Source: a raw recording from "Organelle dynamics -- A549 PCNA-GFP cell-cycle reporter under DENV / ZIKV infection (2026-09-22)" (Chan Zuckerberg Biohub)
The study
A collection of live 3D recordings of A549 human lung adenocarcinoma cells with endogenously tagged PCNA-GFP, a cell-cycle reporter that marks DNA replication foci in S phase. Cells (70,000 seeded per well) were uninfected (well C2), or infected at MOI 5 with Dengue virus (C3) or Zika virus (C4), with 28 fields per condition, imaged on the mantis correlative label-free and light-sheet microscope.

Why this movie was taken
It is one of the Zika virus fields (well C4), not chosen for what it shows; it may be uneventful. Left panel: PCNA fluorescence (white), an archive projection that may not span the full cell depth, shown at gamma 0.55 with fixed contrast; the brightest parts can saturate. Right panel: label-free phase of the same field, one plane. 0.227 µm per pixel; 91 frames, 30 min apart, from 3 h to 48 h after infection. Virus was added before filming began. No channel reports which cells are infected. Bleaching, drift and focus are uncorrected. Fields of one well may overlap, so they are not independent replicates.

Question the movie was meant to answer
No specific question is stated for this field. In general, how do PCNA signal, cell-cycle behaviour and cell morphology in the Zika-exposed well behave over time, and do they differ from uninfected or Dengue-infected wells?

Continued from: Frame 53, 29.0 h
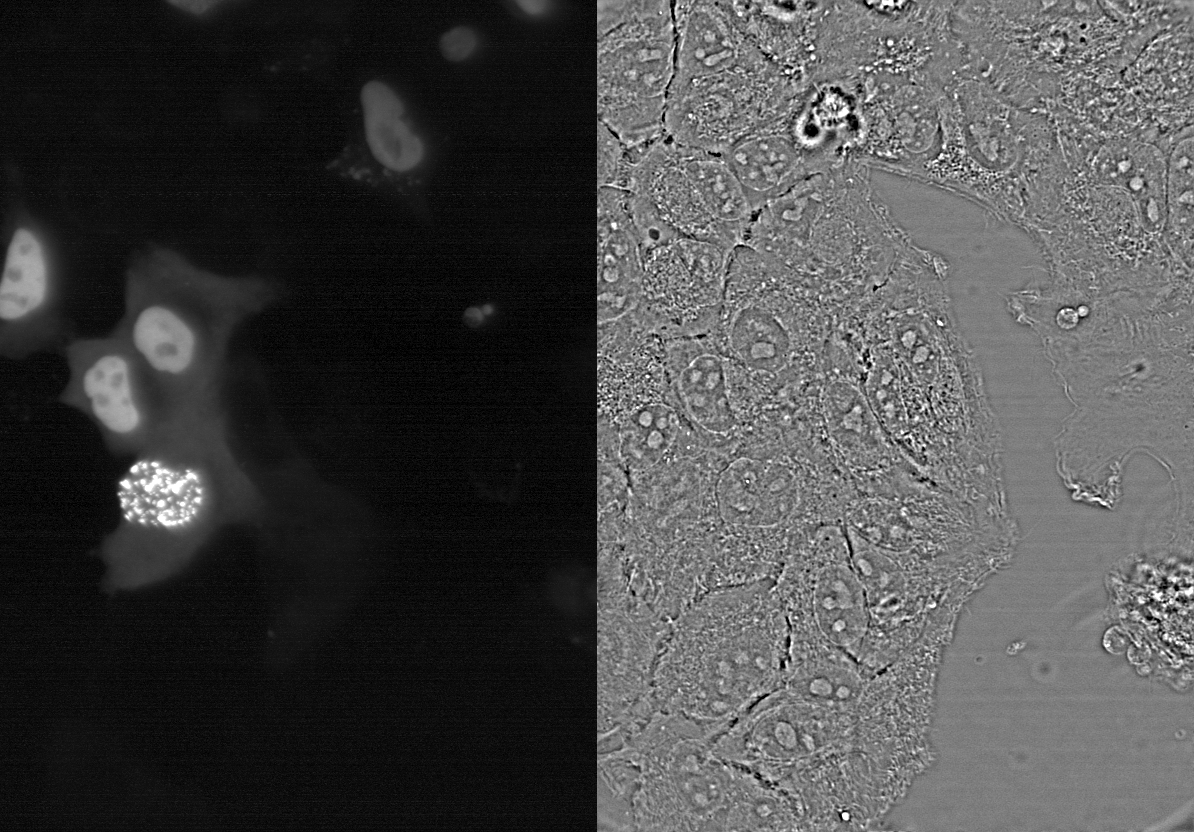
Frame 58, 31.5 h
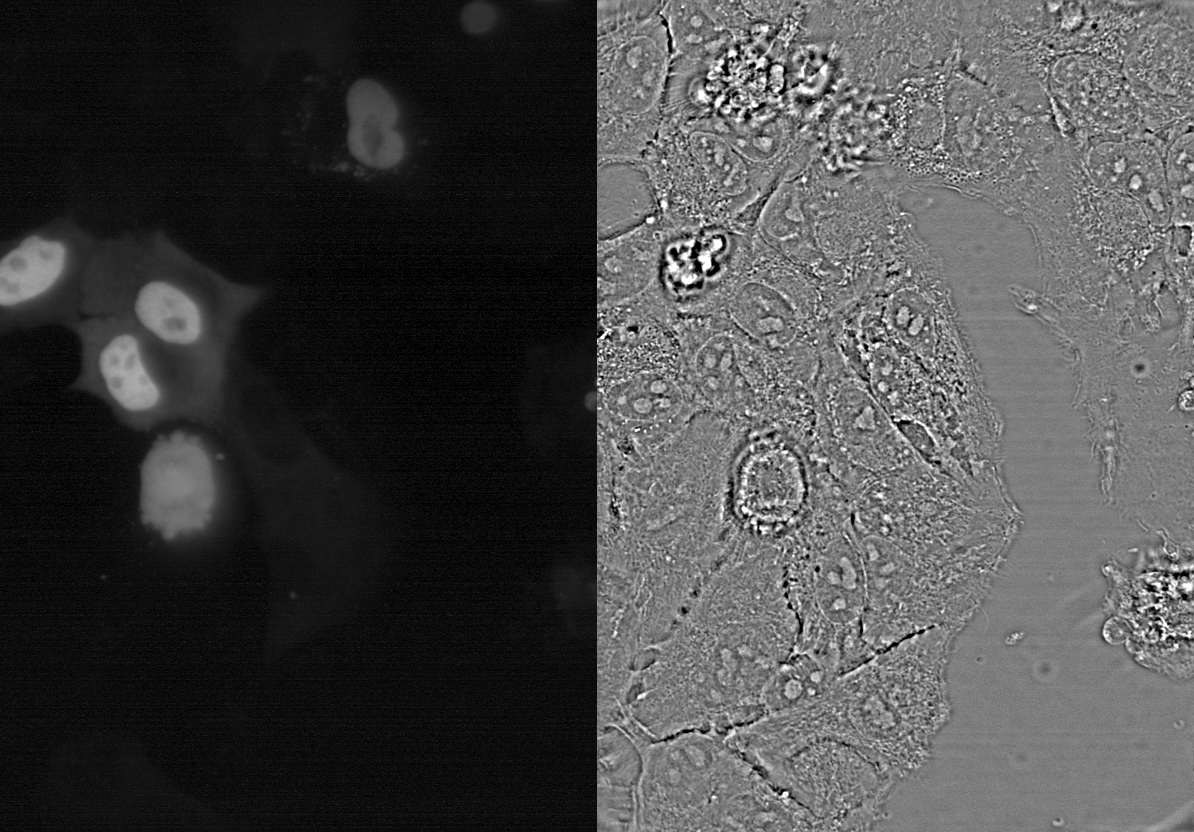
The replicating daughter finishes S phase and enters mitosis, which makes a lasting replication block unlikely. Its late clusters collapse to a few spots by 29.5 h and are gone by 30.0 h, leaving bright PCNA around the nucleoli as clamps unload. S phase therefore lasted about 11.5 h. After roughly 1–1.5 h in G2, its nucleoplasm becomes mottled and its nucleoli fade at 31.0 h, fitting prophase chromatin condensation. By 31.5 h it has rounded with a blebbed edge and PCNA has spread through the cell, so the envelope has broken down; no clear metaphase plate is visible. Its sister and the newer daughters still lack foci, about 27 h and 19 h after separating.

Meanwhile, cell death now appears likely among PCNA-negative cells. One in the main island contracts and blebs at 30.0 h, then shrinks into a refractile cluster, resembling apoptosis. Near the islands' junction, further granular, blebbing cells join the refractile body. Zika-induced death is plausible at this time, but infection status is unknown.

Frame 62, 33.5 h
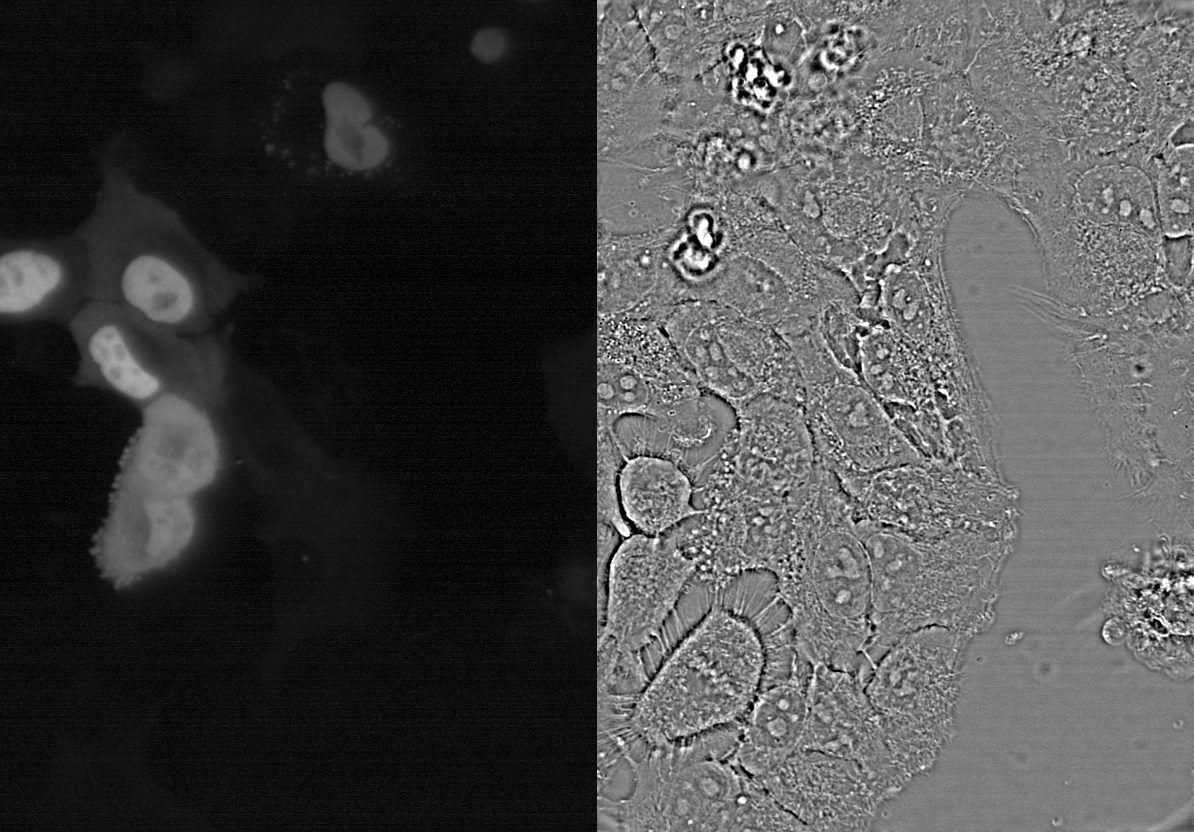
The replicating daughter completes mitosis, giving a second full division cycle in this lineage: about 27.5 h separates its birth from that of its own daughters. Two blebbing daughters have separated by 32.0 h. By 32.5 h their nuclei have re-formed around small excluded nucleoli, and each nucleus lies against a larger, smoother PCNA-poor zone in the cytoplasm. Nuclear PCNA is only modestly enriched at 33.5 h, roughly 1.5-fold over the cytoplasm where it can be compared. They stay pressed together, still blebbing along one outer edge. The older sister and the newer pair remain focus-free, about 29 h and 21 h after separation.

PCNA-negative cells are dividing too. An edge cell contracts around a bar of condensed chromatin at 32.0 h and is flat again by 32.5 h, with two nuclei there at 33.5 h. At the main island's left, a cell contracts around a chromatin band at 33.0 h, anchored by retraction fibres, and two compact daughters occupy its place at 33.5 h. A large neighbour has then contracted around clumped chromatin, so it is probably in mitosis.

Death probably spreads too: beside the refractile remains, another cell becomes granular and blebbed at 32.0 h, then shrinks by 33.5 h. Division and death thus coexist; neither reveals infection status.

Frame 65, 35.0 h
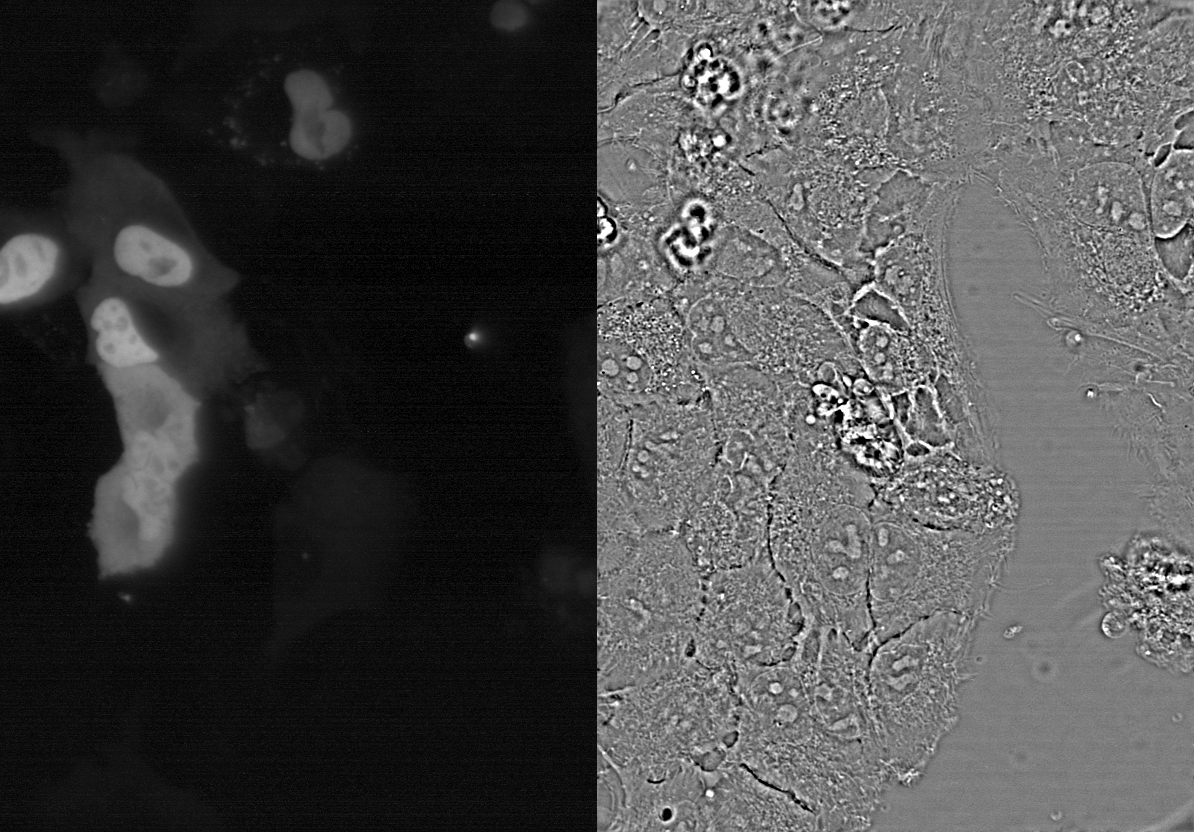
Another cell death probably begins near the main island's free edge: a cell with only faint fluorescence, flat at 33.5 h, has collapsed into a blebbed, refractile cluster by 34.0 h, still tethered by retraction fibres, and it stays shrunken. This speed and blebbing fit apoptosis, with the faint signal concentrating as the cell compacts. The adjacent edge cell also contracts, with a granular cytoplasm, but has not collapsed.

The cells that had contracted at the island's left have flattened by 34.0 h, and more cell profiles now fill the area two cells occupied at 32.5 h: both that dividing cell and its large neighbour have probably left two daughters each. Division therefore continues close to dying cells.

The youngest daughters stop blebbing and flatten, but about 3 h after separating they only modestly enrich PCNA in their mottled nuclei, which bend around the PCNA-poor zones. The older PCNA-positive cells remain focus-free. One has a nucleus that was oval until about 31 h and has since become indented beside its own PCNA-poor cytoplasmic zone. In infected A549 cells, Zika replication vesicles cluster on one side of the nucleus (PMC13288479), which could press on it this way, but an ordinary Golgi–centrosome region or crowding could do the same.

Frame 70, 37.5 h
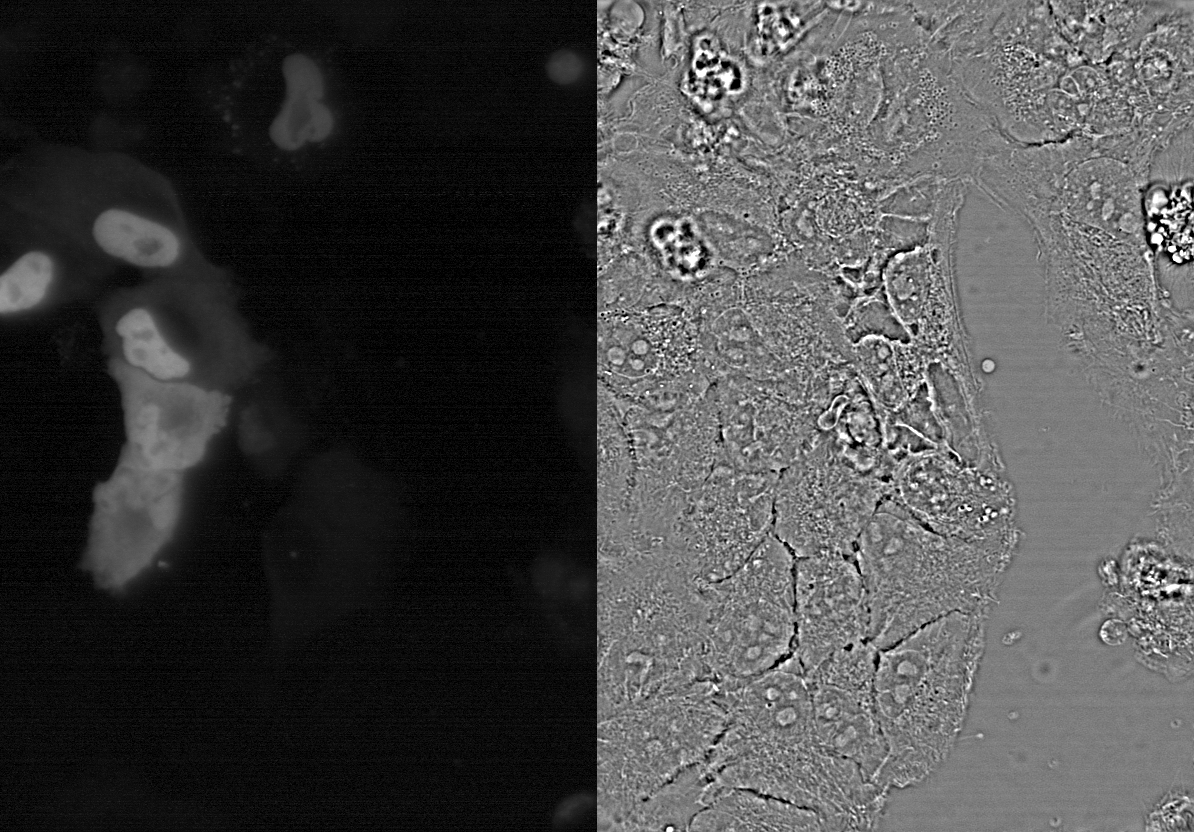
The youngest daughters spread but rebuild their G1 nuclei slowly: about 5.5 h after separating, PCNA is still only slightly enriched in mottled nuclei, whereas the earlier pairs stood out clearly by 4–4.5 h. Each nucleus is bent and squeezed around a PCNA-poor cytoplasmic zone, much like the older indented nucleus. Weak import, a leaky envelope or abnormal nuclear assembly after a faulty mitosis could explain the slow recovery. A pair in an uninfected well was also only modestly enriched 8 h after division, so slowness alone is not a viral sign. The older PCNA-positive cells remain focus-free.

Across the gap, another probable apoptosis occurs: a contracted cell collapses into refractile blebs by 37.0 h. The earlier dead cell's cluster in the main island shrinks, probably through fragmentation, shedding or engulfment, while neighbours stay stretched around open gaps. A cell near the islands' junction develops foamy, vesicle-filled cytoplasm, resembling vacuolation reported for Zika but not specific to it.

A PCNA-negative cell beside these remains divides: it contracts around clumped chromatin at 36.5 h, held by retraction fibres, and two cells with a new border between them replace it at 37.0 h and flatten by 37.5 h.

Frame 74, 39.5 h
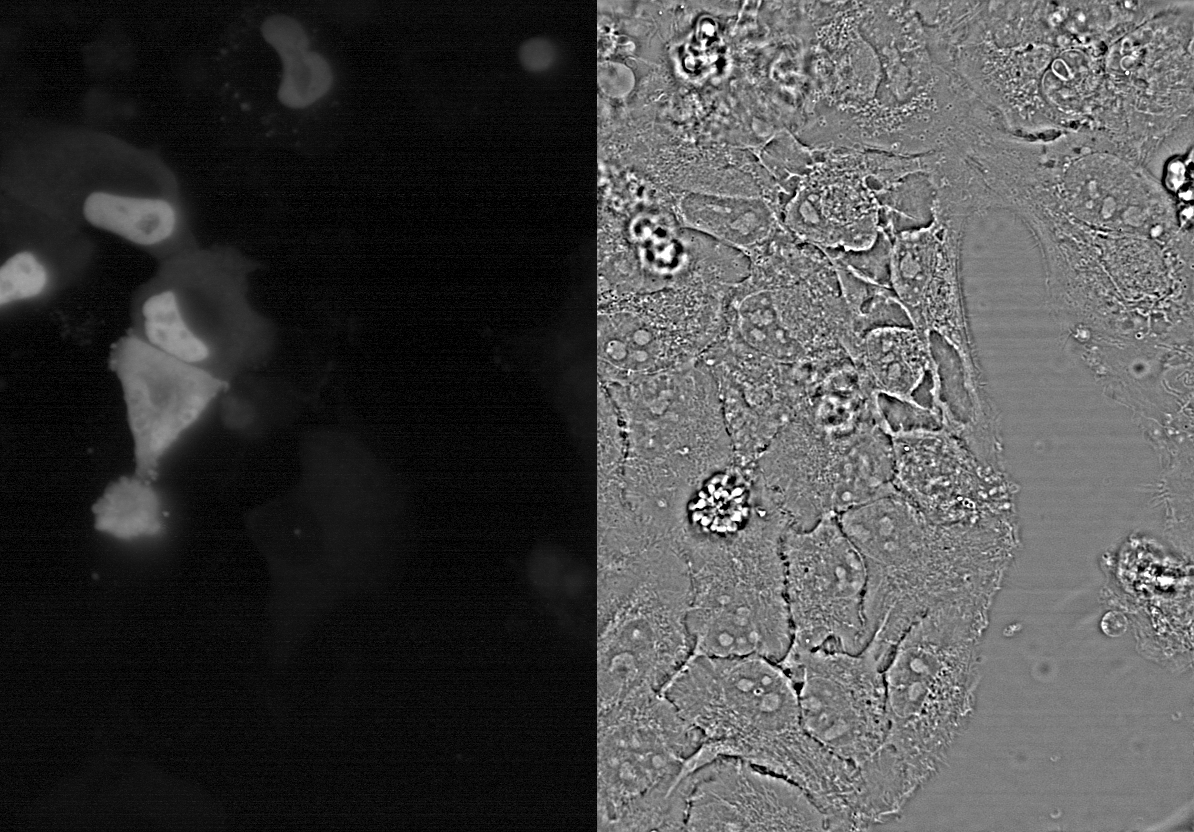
One of the youngest daughters dies about 6 h after separating from its sister, which makes a faulty mitosis or a cell already in trouble more likely than simply slow G1 recovery. It was still flat at 37.5 h, blebbed around its whole edge by 38.0 h and had collapsed into a compact, refractile cluster by 38.5 h. This fits apoptosis. The shrunken body retains its PCNA, arguing against early membrane rupture. Zika-induced death is possible, but infection status is unknown.

Its sister survives, drawing into a triangle with a thin tether toward the dying cell. About 7.5 h after separation it still barely enriches nuclear PCNA, and its faint nucleus seems to curve around a PCNA-poor zone, much like the older cell's indented nucleus. Viral ER remodelling or an ordinary Golgi–centrosome region could explain both. The older PCNA-positive cells remain focus-free.

Near the islands' junction, a granular cell contracts by 39.5 h, opening gaps beside its neighbours, but it has not collapsed.

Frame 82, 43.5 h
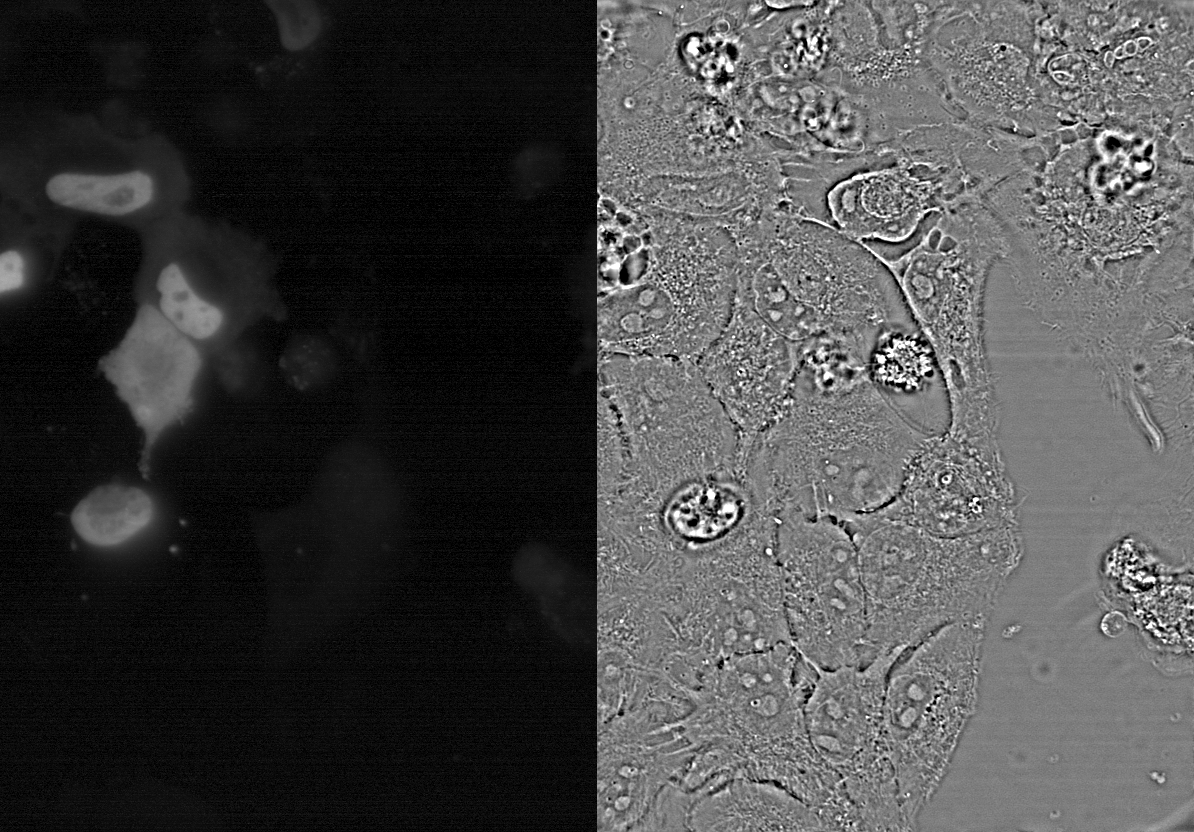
The dying daughter is breaking down slowly. Its blebbed body gathers into bright lobes by 41.0 h, then the lobes merge, and it ends as a smoother, larger, refractile oval at 43.5 h. It still holds PCNA, so its membrane has probably not ruptured; swelling before secondary necrosis is the likeliest reading, since it has not respread.

Its sister broadens but about 11.5 h after separation still barely enriches nuclear PCNA, so its defect persists. The older PCNA-positive cells stay focus-free, about 39 h and 31 h after separation, suggesting prolonged G1 or arrest; uninfected cells here can also stay focus-free for a day or more.

Near the free edge, a PCNA-negative cell collapses between 42.0 and 43.0 h into a blebbed, refractile ball with faint puncta, probably apoptosis. Neighbours now border the vacated space with long, taut-looking edges. The contracted granular cell near the junction remains intact. In the upper island a refractile cluster comes to lie over a broad cell whose rim fills with vacuole-like spaces, perhaps a corpse resting on or being taken up by a neighbour. Death is continuing, but Zika's role remains unproven.

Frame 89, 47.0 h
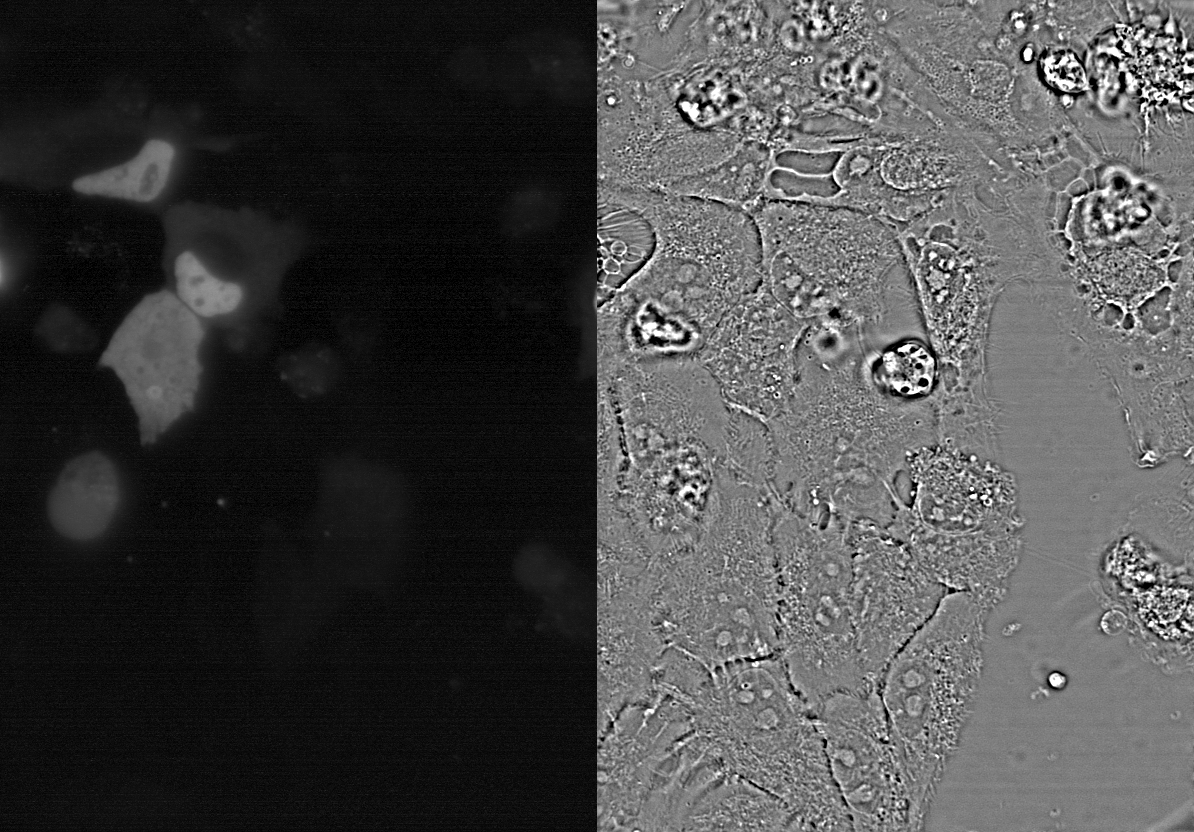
The dying daughter now looks like a terminal corpse. Its lobes bulge at 45.0 h and fuse into a smooth, dim PCNA oval by 46.0 h, while its refractile outline breaks down to granular remains. This fits post-apoptotic swelling; slow PCNA leakage is possible, but the body still holds some, so complete rupture is unlikely. The ball at the free edge likewise exchanges its blebs for a smooth rim by 45.0 h.

Yet cells in the same island still divide. A faintly fluorescent cell near the free edge contracts around clumped chromatin at 45.0 h; its dark nucleus vanishes as the cytoplasmic signal floods in, meaning the envelope has opened. It is round at 45.5 h, held by a fringe of retraction fibres, and by 46.0 h two flat cells with a new border replace it. This late mitosis shows that not every cell in the well has stopped cycling.

The sister survives 15 h after separation, retracting its tether and smoothing its edge. PCNA is almost uniform through the cell, so nuclear retention has not recovered. The older PCNA-positive nuclei remain focus-free; one becomes wedge-shaped, and the indented nucleus still curves around its PCNA-poor zone. In the upper island, another cell blebs into refractile bodies from 44.5–46.0 h, probably dying. The contracted granular cell at the islands' junction respreads, so contraction alone does not predict death here.

